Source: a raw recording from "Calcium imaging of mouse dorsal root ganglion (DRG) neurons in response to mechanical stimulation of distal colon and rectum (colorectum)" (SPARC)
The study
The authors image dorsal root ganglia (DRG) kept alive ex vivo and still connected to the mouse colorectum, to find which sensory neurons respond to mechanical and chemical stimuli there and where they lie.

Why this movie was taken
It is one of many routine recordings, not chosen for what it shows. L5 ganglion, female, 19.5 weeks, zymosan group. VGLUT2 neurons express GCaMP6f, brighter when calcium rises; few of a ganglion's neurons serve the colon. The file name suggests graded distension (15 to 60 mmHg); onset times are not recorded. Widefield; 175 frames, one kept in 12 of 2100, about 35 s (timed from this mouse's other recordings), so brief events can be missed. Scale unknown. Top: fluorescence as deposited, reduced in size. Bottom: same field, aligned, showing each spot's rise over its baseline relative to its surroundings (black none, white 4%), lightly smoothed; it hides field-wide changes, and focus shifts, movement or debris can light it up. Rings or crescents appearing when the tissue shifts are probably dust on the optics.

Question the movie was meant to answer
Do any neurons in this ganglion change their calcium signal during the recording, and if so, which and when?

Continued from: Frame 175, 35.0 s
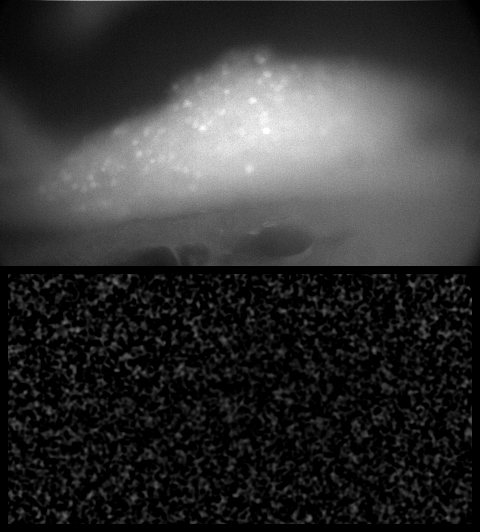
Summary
Somata in this ganglion report spikes through calcium: impulses can invade the cell body, open voltage-gated channels and brighten GCaMP6f until pumps and stores clear the load. Most visible neurons stayed at rest for all 35 s. One small soma in the tapered left end took up calcium by 1.0 s, stayed strongly elevated to about 3.4 s and had fallen to a fifth of its peak by 5.8 s. It rose again by 6.2 s, cleared by about 10 s, and gave two weaker, shorter rises from 10.4 and 12.2 s. A second soma, nearer the middle, rose once from about 15.3 s, held to 18.1 s, and was close to the noise by 20.5 s. The ganglion itself was displaced four times, at about 5.5 to 10, 12.3 to 16.9, 18.7 to 23.4 and 25.1 to 30 s. The regular 6.5 s spacing, the matching repeat recording and the absence of such steps in shear recordings make these the probable distension steps. No soma responded in the last two, and hollow crescents then were probably dust.

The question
Yes: two visible neurons changed their calcium signal. The first did so in four bouts, shown by the frames at 1.0 to 3.4, 6.2 to 7.8, 10.5 to 11.1 and 12.3 to 12.7 s. The second did so once, best seen from 15.7 to 18.1 s, with its tail still present at 18.9 s. A lower-left patch around 18.5 to 20.5 s came with tissue movement and is not a third responder. The movie answers which and when clearly for strong, in-focus responses, but only partly for the whole ganglion, since brief, weak or deep activity could be missed. It does not show that distension drove either cell: one burst before any step, and both were silent in the two strongest.

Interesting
1. The tissue supplies the missing stimulus clock. Four displacements of nearly 5 s, generally growing, match the four 5 s pressure steps of the group's published protocol (PMC6513768). Confidence in their timing is high; that they are the pressure steps is an inference. Recording pressure with the images would settle it.

2. The first neuron's second bout began about 0.4 s after the first step and its fourth within about 0.2 s of the second, but its first came before any step, its third as the first step relaxed, and none came later. This could be a spontaneous burster, perhaps nudged by stretch, or an afferent that adapted. Repeating the steps at random times, then blocking the nerve peripherally, would separate these.

3. The second neuron started almost 3 s into the second step and fired on past its release. A soma at the same place also fired in a shear recording and, briefly, at a different time in the repeat distension recording. Ongoing firing is likelier than distension coding; confidence is moderate, because three short recordings are few. A long unstimulated baseline would test it.

